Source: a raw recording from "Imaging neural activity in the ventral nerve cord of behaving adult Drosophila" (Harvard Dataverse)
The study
The authors open the dorsal thorax of tethered adult female flies so that nerve cord neurons can be imaged by two-photon microscopy while the fly moves its legs on an air-supported ball.

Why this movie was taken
It is one of many trials collected to learn when Moonwalker Ascending Neurons (MAN), which project from the nerve cord to the brain, are active during behaviour. Genotype MAN > GCaMP6s, tdTomato. Left: x-z cross-section of the neck connective; cyan is GCaMP6s (calcium), red is tdTomato (activity-independent), white is both. The line labels a dorsal and a ventral pair, but spots are not individually identified and the fly's left/right is unrecorded. Horizontal scale 0.104 µm/px; vertical is depth, scale unknown. Shifts or changes shared by both colours suggest tissue motion, which is not corrected. Right: simultaneous infrared side view; yellow is a computed tint marking pixels that moved. 300 frames, 0.821 s apart, 0-245.4 s; each is a mean of 2 scans beside one camera snapshot, so steps and walking direction are not resolved. No air puff was recorded.

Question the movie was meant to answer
Does calcium in these axons change over the trial, and does any change relate to what the fly is doing?

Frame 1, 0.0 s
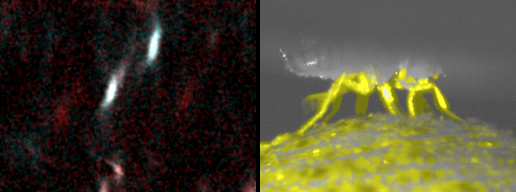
Moonwalker Ascending Neurons carry signals from the nerve cord, where leg movements are organised, up through the neck to the brain. Earlier work linked these cells to backward walking, probably by restraining forward walking. What they report during spontaneous behaviour is the question here. When they fire, calcium enters and GCaMP6s brightens, then fades over a second or more, so it reports bouts of activity rather than single spikes or steps. tdTomato shares the axons but ignores calcium, so a rise in GCaMP6s alone would suggest firing, whereas a change in both suggests that the tissue moved.

The fly appears to be actively moving its legs on the ball: motion is marked along several legs and widely over the ball surface. Whether it is walking, and in which direction, cannot be told. In the connective, two axon profiles stand out, stretched in depth mostly by optical blur. Both carry strong GCaMP6s and tdTomato, with GCaMP6s relatively stronger in the shallower one, while the deepest structures show mainly tdTomato. That difference could reflect calcium or simply unequal expression. With no baseline yet, one frame cannot show whether these axons are active; the test is whether GCaMP6s changes against tdTomato as behaviour changes.

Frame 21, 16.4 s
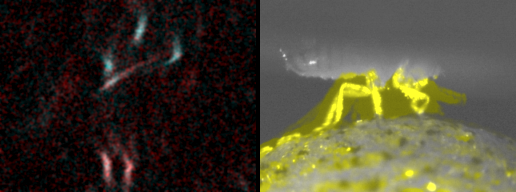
The fly keeps moving its legs throughout, so there is still no resting baseline for these axons. By 14.0 and 16.4 s a probable foreleg is folded and held off the ball, which could be a step, a reach or a grooming-like posture.

That activity probably shakes the neck connective. The two shallow profiles become four at 8.2, 10.7 and 14.0 s, with the deeper ones separating at times, as expected if the tissue jumped between the two averaged scans. By 16.4 s one shallow profile is drawn into a slanting streak. Splitting and smearing dilute GCaMP6s and tdTomato together, so the dimming since the start is not evidence of falling calcium.

The balance between the indicators does change, however. In both shallow axons, probably the dorsal pair, GCaMP6s relative to tdTomato dips at 6.6 s, climbs by about half to a peak near 9.9 s, then eases by 16.4 s. In the deeper, probably ventral, axons it roughly doubles between 7.4 and 13.1 s, later than in the shallow pair. Both sets therefore probably carry changing activity, although the deep ones stay richer in tdTomato. The legs move on either side of these changes, so no behaviour yet explains them.

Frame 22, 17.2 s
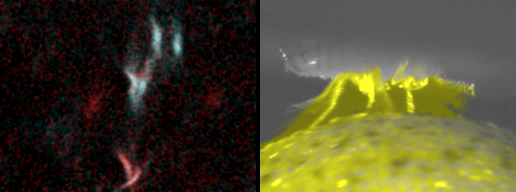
The fly is now driving the ball harder, probably in a burst of walking or vigorous pushing. The ball's speckles blur and motion is marked over most of its visible surface, where at 16.4 s it was patchier. The folded leg is no longer seen: a probable foreleg now stretches straight ahead off the ball, blurred by fast movement, while another leg reaches down to the surface behind it. Direction cannot be read.

The nerve cord seems to be carried along by this effort. The shallow, probably dorsal, axons appear as two upper profiles and a merged, forked pair deeper down, while the deep axons bend into a hook. GCaMP6s and tdTomato shift and distort together, so the connective probably moved during and between the averaged scans; the axons themselves need not have changed shape.

The shallow axons remain richer in GCaMP6s, without a clear rise against tdTomato. Stronger movement therefore brings no obvious MAN calcium response yet, although a small or delayed one could be hidden by the smear.

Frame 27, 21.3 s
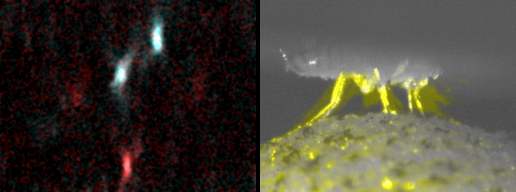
The fly seems to push the ball in pulses rather than steadily. The speckles are smeared at 17.2-18.1 s, sharper at 18.9-19.7 s, smeared again at 20.5 s and crisp by 21.3 s. Its legs change position throughout, and one stretches clear of the ball at 19.7 s, so the lulls are probably pauses or slower stepping rather than true rest.

The neck connective partly follows this rhythm. The shallow axons split or streak when the ball is driven hard, and are still split at 18.9 s, but gather into two compact profiles at 19.7 and 21.3 s. Their reversible changes in shape support tissue movement between or during scans.

At 21.3 s the shallow axons are the brightest of this interval. Their cores are strong in both GCaMP6s and tdTomato, so steadier tissue explains much of the gain, but GCaMP6s also gains modestly on tdTomato from 18.1 to 20.5 s, so calcium probably edged up. The deep axons go the other way: between 18.9 and 21.3 s GCaMP6s falls by about half against tdTomato. Activity in the two sets therefore need not move together.

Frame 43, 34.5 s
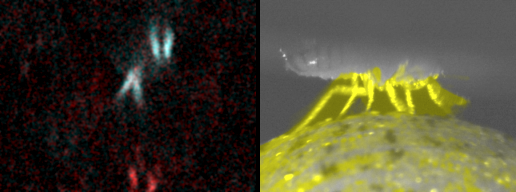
The fly finally gives these axons a resting baseline, and the shallow, probably dorsal, MANs go quiet with it. The ball is almost still by 22.2 s, with GCaMP6s barely reduced at 23.0 s. The forelegs alone then sweep ahead of the body, clear of the ball at times, perhaps rubbing or grooming, and at 25.4 s almost the whole fly rests. Over about three seconds GCaMP6s falls in both shallow axons to roughly a quarter of its earlier level against tdTomato, while the profiles stay compact, so smearing cannot explain the loss. Such a decline fits calcium being cleared after firing drops, and suggests that foreleg movement alone does not drive these cells.

The fly is moving again by 26.3-27.1 s, when GCaMP6s is still near its lowest, and GCaMP6s returns by 27.9 s, staying high through 34.5 s despite looping and splitting. At both ends of the pause movement changes a frame or two before calcium, although indicator lag means firing need not have followed it. The shallow axons' earlier GCaMP6s richness was therefore largely activity, not just expression. The deep axons stay tdTomato-dominated, with little change.

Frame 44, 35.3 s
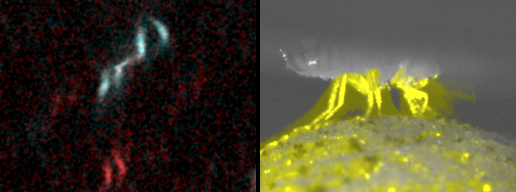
The shallow, probably dorsal, MANs stay active as the fly keeps working its legs. Their GCaMP6s remains strong relative to tdTomato, well above the level reached in the earlier pause, with no clear further rise or fall. The legs toward one end, probably the forelegs, have drawn into a bent cluster, and the ball's speckles are sharper than at 34.5 s, so the ball may have slowed briefly. GCaMP6s fades too slowly to reveal whether firing dipped with it.

The connective is still being jolted. The shallow axons, split into an upper pair and a lower fork at 34.5 s, are now partly joined by a slanting streak, suggesting that the tissue slid during a scan instead of only shifting between scans. The deep axons curve and shift sideways too, so this is motion of the cord, not remodelling of axons. They remain tdTomato-dominated, with no visible calcium response.

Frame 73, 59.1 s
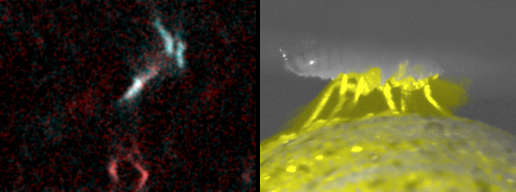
The shallow, probably dorsal, MANs now rise and fall together twice while the fly keeps driving the ball. GCaMP6s is high in both until 42.7 s, weakens from 43.5 s and reaches a trough at 46.0-46.8 s, with tdTomato persisting. It recovers by 47.6 s, is fully back at 50.9 s, dips less deeply at 54.2-55.0 s, and is strong again by 55.8 s, before fresh smearing at 59.1 s.

Neither fall is a repeat of the earlier pause. The ball is moving strongly at 43.5-46.0 s, as calcium declines into its trough, and is heavily blurred at 54.2 s, during the shallower dip; its sharper speckles at 55.0 s come when that dip is already under way. A brief slowing at 50.1 s, by contrast, precedes a rise. Calcium in these axons therefore does not simply follow how hard the fly pushes. They may follow a particular action, posture or walking direction, which single snapshots cannot reveal.

The deep axons bend and separate as tissue moves. Their GCaMP6s stays below tdTomato but creeps upward over the interval, without matching the shallow pair's cycles.

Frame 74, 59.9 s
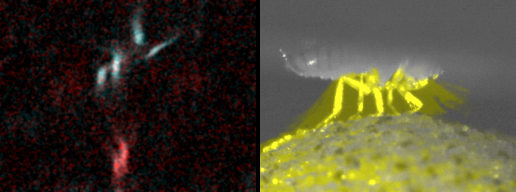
The shallow, probably dorsal, MANs stay active as the fly keeps moving its legs, though the ball may have slowed for a moment: its speckles sharpen and motion marking over it becomes patchier, while the legs remain strongly marked. GCaMP6s stays ahead of tdTomato in all the shallow profiles, without the pale fade of the earlier falls. This slowing is less than a second old, too brief for the indicator to show whether firing dropped with it.

The connective is still being thrown about. The shallow pair now appears as four profiles, probably the same two axons caught at different positions in the two averaged scans; one is sheared into a slant, as if the tissue slid while it was being scanned. The bright core seen at 59.1 s has dimmed in both GCaMP6s and tdTomato, so smearing explains it better than falling calcium. The deep axons have merged into one band, still tdTomato-dominated, with no visible calcium response.

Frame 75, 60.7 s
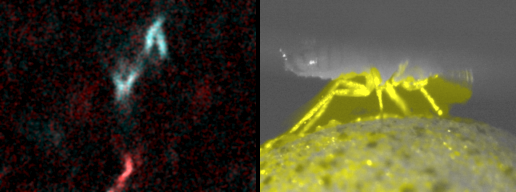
The shallow, probably dorsal, MANs remain active through what looked like a slowing of the ball, and GCaMP6s may even have edged up. Their profiles look less mixed with tdTomato than at 59.9 s, most clearly in the upper pair. That shift in balance is not what tissue motion alone should produce, but one noisy, distorted frame cannot establish a new calcium rise. The fly has swung its legs into new positions, with long limbs stretched out at one end, and motion marking covers the ball more widely again, so the slowing did not become a real pause. Sustained GCaMP6s therefore fits continued movement, although slow decay would also carry it across so short a gap.

The connective is still shifting: the four separate profiles now converge into an arch above and a fork below, linked by a faint bridge, while the deep axons bend into a hook. Those deep axons stay tdTomato-dominated, without a visible calcium response.

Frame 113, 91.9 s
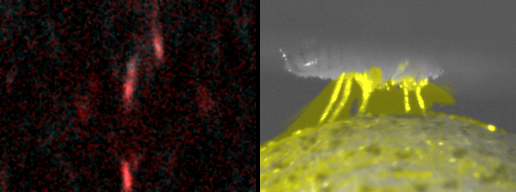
The shallow, probably dorsal, MANs now fall quiet even though the fly is still moving. They stay active to about 71 s, then lose GCaMP6s to a trough at 74.7 s, partly regain it by 76.3 s and peak in both axons at 81.3 s. Calcium declines from 82.1 s and is near its floor by 88.7 s, leaving mostly tdTomato at 91.9 s. Tissue motion cannot remove one indicator and spare the other, and the recovery just before argues against bleaching.

The ball turns throughout, and its speckles are smeared at 87.0 s but sharp at 81.3 s, so vigour does not sort the active and quiet states. The forelegs differ more: motion marking shows them sweeping well ahead of the body during the active stretch, but over roughly half that area once the axons are quiet. In other recordings MANs are more active in ball pushing and backward walking than in forward walking (PMC10076225), so this may be a switch of action, but direction is unseen here.

GCaMP6s in the deep axons also drops, to less than half its level near 68 s, partly in step with the shallow pair.

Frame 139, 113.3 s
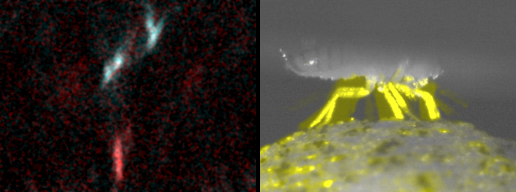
The shallow, probably dorsal, MANs stay mostly quiet for about twenty seconds while the fly keeps working its legs, then become strongly active together. From 91.9 to 110.0 s both axons are dominated by tdTomato, except for a modest GCaMP6s rise at 101.0-102.6 s, stronger in one axon and gone by 105.9 s. GCaMP6s starts to return at 110.8 s and floods both axons by 111.7 s, staying strong at 113.3 s. Motion slants and forks the profiles but cannot explain this selective gain, and the recovery again argues against bleaching.

The quiet stretch includes vigorous ball motion, with speckles heavily smeared at 105.9 s, which further weakens a simple link to vigour. A probable hindleg is also stretched far back at 97.7-99.3 s, so that posture alone does not activate these axons. The clearest difference lies in the forelegs: late in the quiet stretch they sweep only a small area ahead of the body, and a wider one once calcium is high. The ball slows briefly at 108.4 s and is moving again before the rise, so MANs may mark a switch in action, but direction remains unresolved.

GCaMP6s in the deep axons rises modestly too at 111.7 s, then falls back by 113.3 s.

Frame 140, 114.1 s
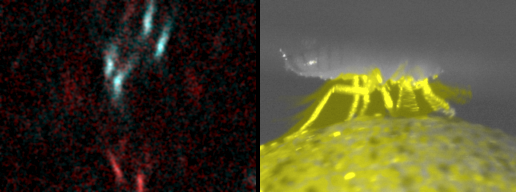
The shallow, probably dorsal, MANs stay strongly active as the fly drives the ball hard again. GCaMP6s dominates tdTomato in every shallow profile, and the balance leans about a fifth further toward calcium than at 113.3 s, although one distorted frame cannot secure a new rise. Motion marking now spreads over most of the ball and nearly all the legs: one limb is blurred into a ladder-like smear by fast movement, and others have swung into new positions.

The patchy ball marking at 113.3 s was a short lull, since the ball was also marked almost throughout at 110.0 and 111.7 s. GCaMP6s stayed high across that lull, as its slow decay would allow, so this frame cannot show whether the axons lead or follow the push.

The effort probably jolts the connective too. The two shallow axons appear as four profiles and the deep structure as two separated streaks, most likely shifted copies from the averaged scans. The deep axons remain tdTomato-dominated, without a visible calcium response.

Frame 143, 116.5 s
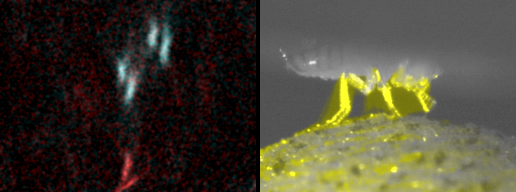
The shallow, probably dorsal, MANs stay active through this stretch of continued leg movement, with at most a slight easing at the end. GCaMP6s remains well ahead of tdTomato at 114.9 s. At 115.7 s both axons brighten into compact profiles, but their cores are strong in both indicators, so the two averaged scans probably just overlapped better. That brief gathering of four profiles into two supports reading the four as doubled images of the same pair. By 116.5 s they have split again and look paler, with tdTomato mixed in more evenly. This could be the start of a calcium decline, but it is small beside the earlier collapses.

The fly keeps repositioning its legs. The ball's marking is patchier than at 114.1 s, yet its speckles are drawn into streaks, so it is probably still turning. Sustained GCaMP6s fits one continuing bout, without showing which action drives it. The deep axons shift and hook but stay tdTomato-dominated.

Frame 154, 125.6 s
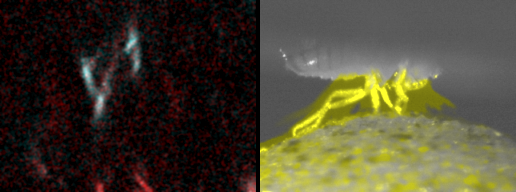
The shallow, probably dorsal, MANs stay active for several more seconds, then seem to ease without falling silent. GCaMP6s is strong in both at 118.2 and 119.8 s, so the paling at 116.5 s was not the start of a collapse. By 123.9 s both are paler, one almost evenly mixed with tdTomato. They are compact there, so splitting is an unlikely cause. GCaMP6s partly regains its lead by 125.6 s, so this may be only a brief drop in firing.

The fly keeps moving its legs throughout. The ball is smeared through most of the bout but sharper at 123.9 s, which fits a short slowing alongside the dip, although earlier mismatches make one coincidence weak evidence. At 125.6 s two legs at the abdominal end, probably hindlegs, are stretched out together and the ball is blurred again.

The connective is displaced sideways and deeper at 125.6 s, carrying shallow and deep axons together. The deep ones remain tdTomato-dominated.

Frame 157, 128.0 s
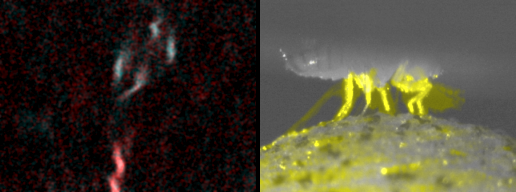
The shallow, probably dorsal, MANs recover from their brief easing, so the dip at 123.9 s was not the end of the bout. GCaMP6s leads tdTomato again at 126.4 s and is strong in both compact profiles at 127.2 s, especially the upper one. By 128.0 s the pair has split and dimmed in both indicators, mostly from tissue motion; one slanted profile is more mixed with tdTomato, so a slight calcium decline is possible but unproven.

During the recovery the fly keeps at least one probable hindleg stretched far back, and at 127.2 s a probable foreleg reaches forward off the ball. By 128.0 s the legs are drawn in and more upright, with the ball's speckles sharper. The hindleg posture is not enough to explain the activity, because a hindleg was stretched similarly at 97.7-99.3 s with the axons quiet. The wide forward sweep of the forelegs is a better candidate, as it also went with high calcium earlier, but a single upright snapshot cannot show that this action has stopped.

The deep axons fork and rejoin, still tdTomato-dominated.

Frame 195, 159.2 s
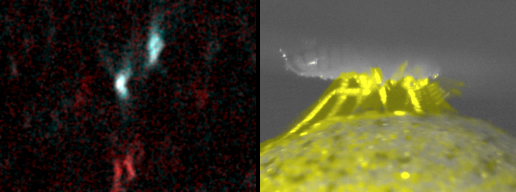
The shallow, probably dorsal, MANs go quiet three times here, always as a pair. GCaMP6s stays high to 129.7 s, falls to a floor at 135.5 s, returns abruptly by 137.1 s, drops to about half its peak at 140.4-141.2 s and is strong again at 142.9-143.7 s. It then declines over about five seconds, stays low from 148.6 to 157.6 s, and is back within two frames by 159.2 s. tdTomato persists through the lows, so tissue motion explains neither losses nor recoveries. The falls are slower than the rises, as expected from an indicator that clears slowly.

No simple posture or vigour sorts these states. A probable hindleg is stretched far back at 138.7 and 159.2 s with high calcium, but also at 140.4-141.2 s with calcium reduced. The ball is smeared at 133.0 s with low calcium and sharper at 138.7 s with high. The forelegs sweep less far ahead during the two long lows than just before them, yet not clearly more during the recovery at 142.9 s. An unseen switch in action or walking direction remains possible. The deep axons split and stay tdTomato-dominated, with GCaMP6s lowest around 148-152 s, during the long shallow low.

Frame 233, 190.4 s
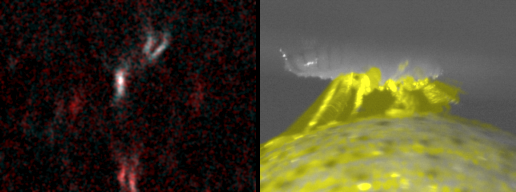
The shallow, probably dorsal, MANs stay active through a brief slowing, later fall quiet while the fly keeps moving, and then begin to recover. At 160.1-161.7 s the ball nearly stops, with legs still shifting, yet GCaMP6s stays at its full level in both axons. Slow decay could carry it across part of so short a lull, but the earlier, longer pause was already ending in a fall.

Calcium remains mostly high to 176.5 s. It looks reduced at 174.8 s, when the ball is again briefly slower, but recovers a frame later. The lasting decline runs from 177.3 s, with the ball moving, to a floor at 184-188 s; GCaMP6s partly returns by 189.7-190.4 s. Neither vigour nor leg arrangement predicts this: calcium is lowest with the ball heavily smeared at 185.5 s, and already reduced at 179.7 s with a probable hindleg stretched back. A change of action or direction could explain it, but is not visible.

The deep axons now show their own response. At 187.2-188.0 s their GCaMP6s more than doubles against tdTomato while the shallow pair is at its lowest, so this is neither light leaking from the shallow axons nor shared tissue motion.

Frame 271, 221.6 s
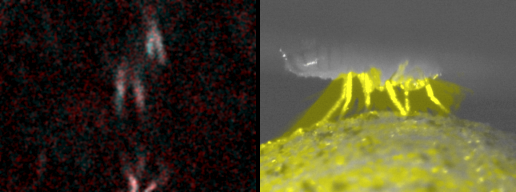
The shallow, probably dorsal, MANs complete their recovery and stay largely active. GCaMP6s sags at 191.3 s, is strong in both axons by 193.8 s and stays high, with moderate values as the profiles split at 201.1 and 206.0 s. It eases at 209.4-210.1 s, rebounds at 210.9 s, and at 221.6 s is pale again, closer to balance with tdTomato. Splitting explains some of that dimming, but not the changed balance.

The deep, probably ventral, axons give their clearest response. Almost pure tdTomato at 214-215 s, they gain GCaMP6s over about five seconds until it is several times stronger at 220.0 s, nearly matching tdTomato, while tdTomato itself barely changes. The shallow pair eases just as the deep axons are near their peak, so the two sets are not simply driven together. Their calcium probably rose through their own firing.

The fly keeps working its legs throughout, without an obvious new action as the deep axons brighten. The heavily smeared ball at 210.9 s accompanies strong shallow calcium, yet an equally heavy smear at 190.4 s came with only modest calcium, so vigour still fails as an explanation. An unseen change in action or direction remains possible for either set.

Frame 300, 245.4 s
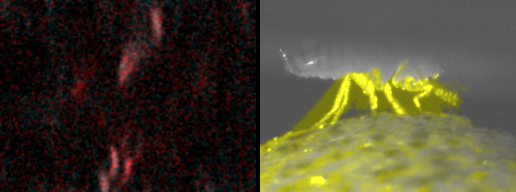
The shallow, probably dorsal, MANs complete one last cycle as a pair, ending quiet. GCaMP6s recovers by 223.3 s, sags at 225.0 s, then climbs to its strongest of the trial near 234 s before falling in stages until tdTomato dominates both at 245.4 s. The deeper of the two is paler during the fall, perhaps from unequal firing, clearance or expression. Bleaching would not follow such a late peak with so quick a collapse.

The peak accompanies an unusual effort. Around 231.5-234.0 s the hindlegs are braced wide with raised knees, forelegs and middle legs are pulled up or under the body, and the abdomen shifts. This is probably pushing or struggling against the ball, and MANs are reported to be active in pushing (PMC10076225). The fly still turns the ball vigorously as calcium falls, with ordinary-looking leg movements, so the action may matter more than the vigour. This remains a guess.

The deep axons are also active. Their GCaMP6s is still high at 222-223 s, falls by 226.6 s, peaks again at 229.9 s and has roughly halved by 234.0 s, while the shallow pair keeps climbing. Both sets therefore respond during movement, on different schedules.

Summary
Moonwalker Ascending Neurons carry nerve cord signals to the brain. Calcium entering during firing brightens GCaMP6s, while tdTomato marks the same axons regardless of activity. The shallow, probably dorsal, pair cycled repeatedly between active and quiet, almost perfectly together. Calcium was high at the start and fell after the ball stopped at 22.2 s, returning by 27.9 s once movement resumed. Further lows came near 46.0-46.8, 74-75, 85-110 (with a small rise at 101-103), 133-136, 141, 147-158, 181-189 and 239-245 s, nearly all with the ball still turning. Calcium was strongest near 234 s, around a strenuous bracing of the legs. The deep, probably ventral, axons carried less GCaMP6s but were not silent: it was raised for most of the first 19 s, briefly at 187-188 s, and strongly at 218-223 and 229-231 s. The connective moved throughout, splitting and bending profiles in both indicators, but selective GCaMP6s losses and recoveries rule out motion or steady bleaching as the main cause.

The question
Partly answered. Calcium clearly changes: in the shallow axons GCaMP6s leads at 35.3 s, is nearly absent beside persistent tdTomato at 91.9 s, returns by 111.7 s and is low again at 245.4 s. Its relation to behaviour is looser. The one long pause was followed by a fall, but a shorter slowing at 160-162 s was not, and calcium was low during heavy ball motion at 87.0, 105.9, 185.5 and 245.4 s; the extent of ball movement did not track it. Leg posture in snapshots was inconsistent. The best visible correlate was how far the forelegs swept ahead of the body, wide in many active stretches and narrow in the long quiet one (correlation about 0.5 after averaging over 2.5 s). It failed at 46 s and at 158-163 s, and was found by searching this trial, so it is a lead, not a cause. Other recordings link MANs to pushing and backward walking more than to forward walking (PMC10076225); that would fit, but direction is unseen here.

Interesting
1. The shallow axons rise and fall as a pair (correlation 0.96), suggesting shared input or coupling that reports a whole-body state more than the movement of one side. I am confident of the slow synchrony, although shared tissue motion adds a little to it and brief differences could be hidden. Faster, motion-corrected imaging during left and right turns would test it.

2. The deep axons have their own schedule. They brightened at 187-188 s with the shallow pair at its lowest, and rose from almost none at 215 s to their peak at 220 s while the shallow pair stayed near its usual level. I am confident these are selective GCaMP6s changes, less so that the axons are the ventral MANs. Imaging the ventral pair with its own driver would settle that.

3. The shallow axons can be quiet for over twenty seconds in a moving fly, then become strongly active within two frames. This suggests switching between motor states, perhaps with quiet during steady forward walking and activity during pushing or reversing. The switching is certain, the meaning a guess. Ball rotation and foreleg tracking, aligned to calcium onset with indicator decay modelled, would test it.

